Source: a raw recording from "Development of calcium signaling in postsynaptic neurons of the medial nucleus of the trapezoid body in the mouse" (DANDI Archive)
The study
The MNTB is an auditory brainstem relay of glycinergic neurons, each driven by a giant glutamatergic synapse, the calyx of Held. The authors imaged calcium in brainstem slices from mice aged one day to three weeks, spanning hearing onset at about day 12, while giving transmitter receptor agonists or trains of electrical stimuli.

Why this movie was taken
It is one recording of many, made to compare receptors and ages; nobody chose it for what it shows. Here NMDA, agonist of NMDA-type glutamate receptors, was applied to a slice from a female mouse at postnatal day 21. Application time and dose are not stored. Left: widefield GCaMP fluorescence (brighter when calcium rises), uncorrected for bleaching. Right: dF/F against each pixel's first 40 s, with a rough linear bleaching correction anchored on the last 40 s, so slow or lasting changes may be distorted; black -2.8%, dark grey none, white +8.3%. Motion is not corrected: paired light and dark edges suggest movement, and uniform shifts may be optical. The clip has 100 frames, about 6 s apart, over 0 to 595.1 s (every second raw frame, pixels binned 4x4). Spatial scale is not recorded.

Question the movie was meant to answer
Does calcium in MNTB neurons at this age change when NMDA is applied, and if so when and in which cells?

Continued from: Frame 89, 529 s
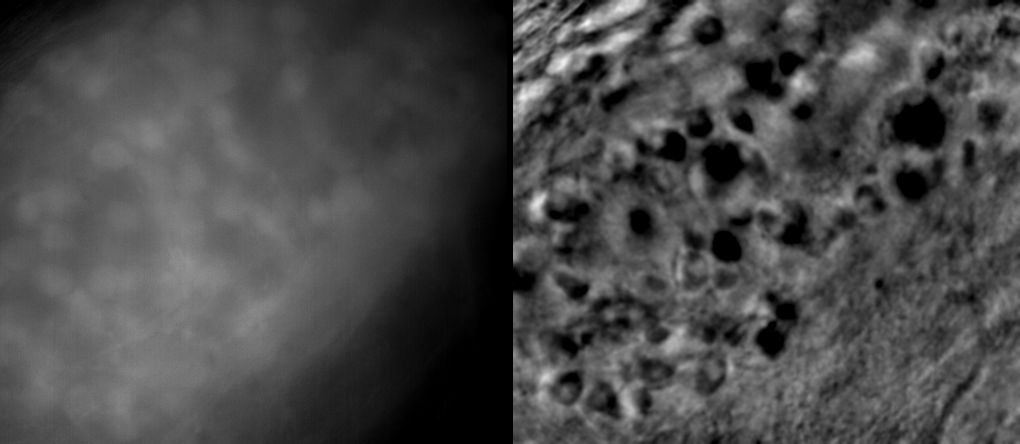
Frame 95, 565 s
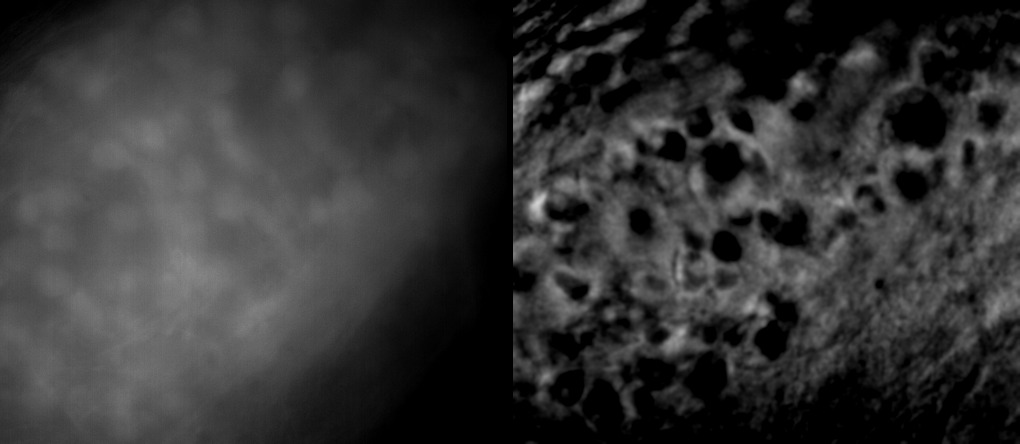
Several more MNTB neurons begin losing GCaMP signal almost together, and none shows a calcium rise first. The ring-like soma at the right end of the lowest row starts to darken at its lower side by about 541 s, clearly by 547 s, then fills further through 559 s, leaving a pale notch. A compact soma in mid-cluster, beside an already dark cell, shades slightly by 553 s and darkens sharply by 559 s. A small cell in the lower cluster starts to fall at about 553 s and has lost roughly 3% of its local fluorescence by 565 s, though it stands out less in dF/F because it began slightly pale. A softer loss also starts near the upper row at about 559 s, probably in a cell out of focus. All precede the marginal lighting drop at 565 s, so they are cellular, and my earlier inference that the ring-like cells were keeping their indicator no longer holds for this one.

Partial shading followed by rapid loss resembles the earlier failures and probably reflects membrane rupture and leakage, although a calcium fall remains possible. The mid-cluster soma lies next to a lost neuron, but the others are well apart, so contact spread is not required. Most other mid-field somata neither brighten nor fail, leaving NMDA-evoked calcium entry undetected; cells near the margins are unreadable at 565 s.

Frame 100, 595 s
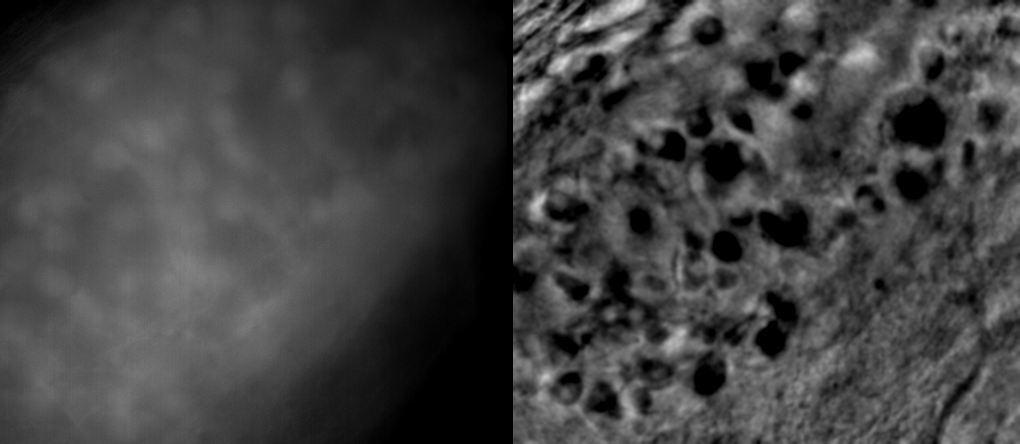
MNTB neurons that began failing before 565 s go on losing GCaMP signal to the end of the recording, and none shows a calcium rise that would mark an NMDA response. The mid-cluster soma beside an already dark cell is mottled at 565 s and fills in by about 577 s, while the ring-like soma at the end of the lowest row closes most of its pale notch by 595 s. The small cell in the lower cluster, already fading at 565 s, keeps falling and is distinctly dark by 583 to 589 s, and the soft loss near the upper row deepens too. All are probably draining indicator through ruptured membranes. A round cell right beside the small failing one holds its signal throughout, which argues against a shared movement or lighting cause.

The other ring-like lower cells and one near the upper edge keep pale interiors, so loss remains selective. Vulnerability from slicing, light or NMDA could each explain it. The bleaching correction is anchored on these last 40 s, so a small, sustained calcium rise shared by many neurons could be hidden; the movie shows no clear somatic response but cannot prove NMDA insensitivity.

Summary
MNTB principal neurons fire inhibitory output when the calyx of Held excites them, mainly through AMPA receptors when mature. NMDA receptors could add calcium entry, directly or through depolarisation. Here no neuron showed a clear calcium rise. From 0 to 18 s the somata looked stable; from about 24 s two diffuse patches dimmed between them, and by 84–96 s a third at the lateral edge. A round upper soma then lost its signal at 126–138 s, the central soma at 156–174 s, and upper and lateral cells at about 190–240 s. After a pause came one loss in the upper cluster at 277–319 s, a ring-like soma overlapping it at 463–481 s, a border cell finishing at 493–505 s, and several nearly together from 541 s to the end. Softer losses appeared at about 180, 300 and 560 s. Most neighbours did not fail with them.

Each clear loss removed about 3–6% of local fluorescence and left some cells darker than the surrounding haze. These staggered, lasting falls probably reflect membrane failure and leakage of indicator; the soft-edged ones look like the same event in neurons out of focus. Intracellular acidification, which dims GCaMP, or lowered calcium in initially loaded cells could contribute. Marginal darkening at 391, 427 and 451–457 s reversed across cell-free tissue too, so it was lighting. Slow drift, loss of focus and general fading, roughly 30% by the end, continued throughout.

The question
The movie answers this partly. No soma shows a distinct calcium rise: apart from one cell that sharpened into view and gained about 3% on its surroundings gradually from the start, probably through focus, no soma gained more than about 1% in a step. An AMPA recording from the same mouse, examined in the same way, shows somata jumping by up to about 6% over their surroundings, on top of a field-wide rise of about 10%, at 145–180 s. NMDA recordings from another P21 mouse and from a P14 mouse also show rises starting at about 150 s. So a large somatic NMDA response would have been seen here if the agonist arrived, and the lack of one is a property of this slice or application, not of every P21 MNTB. Field-wide ripples of 1–1.5%, for example at 102–132 s, are probably lighting, but a weak neuropil response cannot be excluded.

Signal instead falls in selected neurons: compare 0 s with 228 s (central, upper and lateral somata), then 445 s with 595 s (border, mid-cluster and lowest-row somata). These falls are unlikely to be simple calcium decreases. Several began before 100 s, and a soma in another P21 recording vanished before 54 s, so loss of signal need not depend on NMDA. The movie cannot establish insensitivity: drug arrival is unverified, and fading, drift, 6 s sampling and the bleaching correction could hide small, brief or shared rises.

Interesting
1. Neurons fail individually, some after partial shading, while neighbours persist. This suggests a cell-specific threshold for membrane failure. Slicing alone leaves calcium-loaded and membrane-permeable neurons near the cut surface (PMC11232372). I am fairly confident of the selective loss, less of rupture, and unsure about NMDA's role. Propidium iodide with a calcium-insensitive red protein would test rupture; vehicle, light-only and NMDA-blocker controls would test cause.

2. Several losses occur in neighbouring cells: the upper pair, the lateral group and the overlapping pair in the upper cluster. Shared slicing damage, local swelling or released glutamate could link them, but other losses are isolated, so chance is possible. Confidence is low. Mapping loss times against cell positions and depth across slices, with shuffled controls, would test this.

3. One soma, bright and filled at 0 s, loses its excess light steadily, to about half by 252 s and about a fifth at the end, without ever dropping abruptly. Defocus alone would spread that light, not remove most of it, so faster bleaching of a focused cell, a slow leak from a stressed, indicator-filled neuron, or falling calcium are likelier. Confidence is low. Confocal stacks with a nuclear marker and a calcium-insensitive reference would separate these.

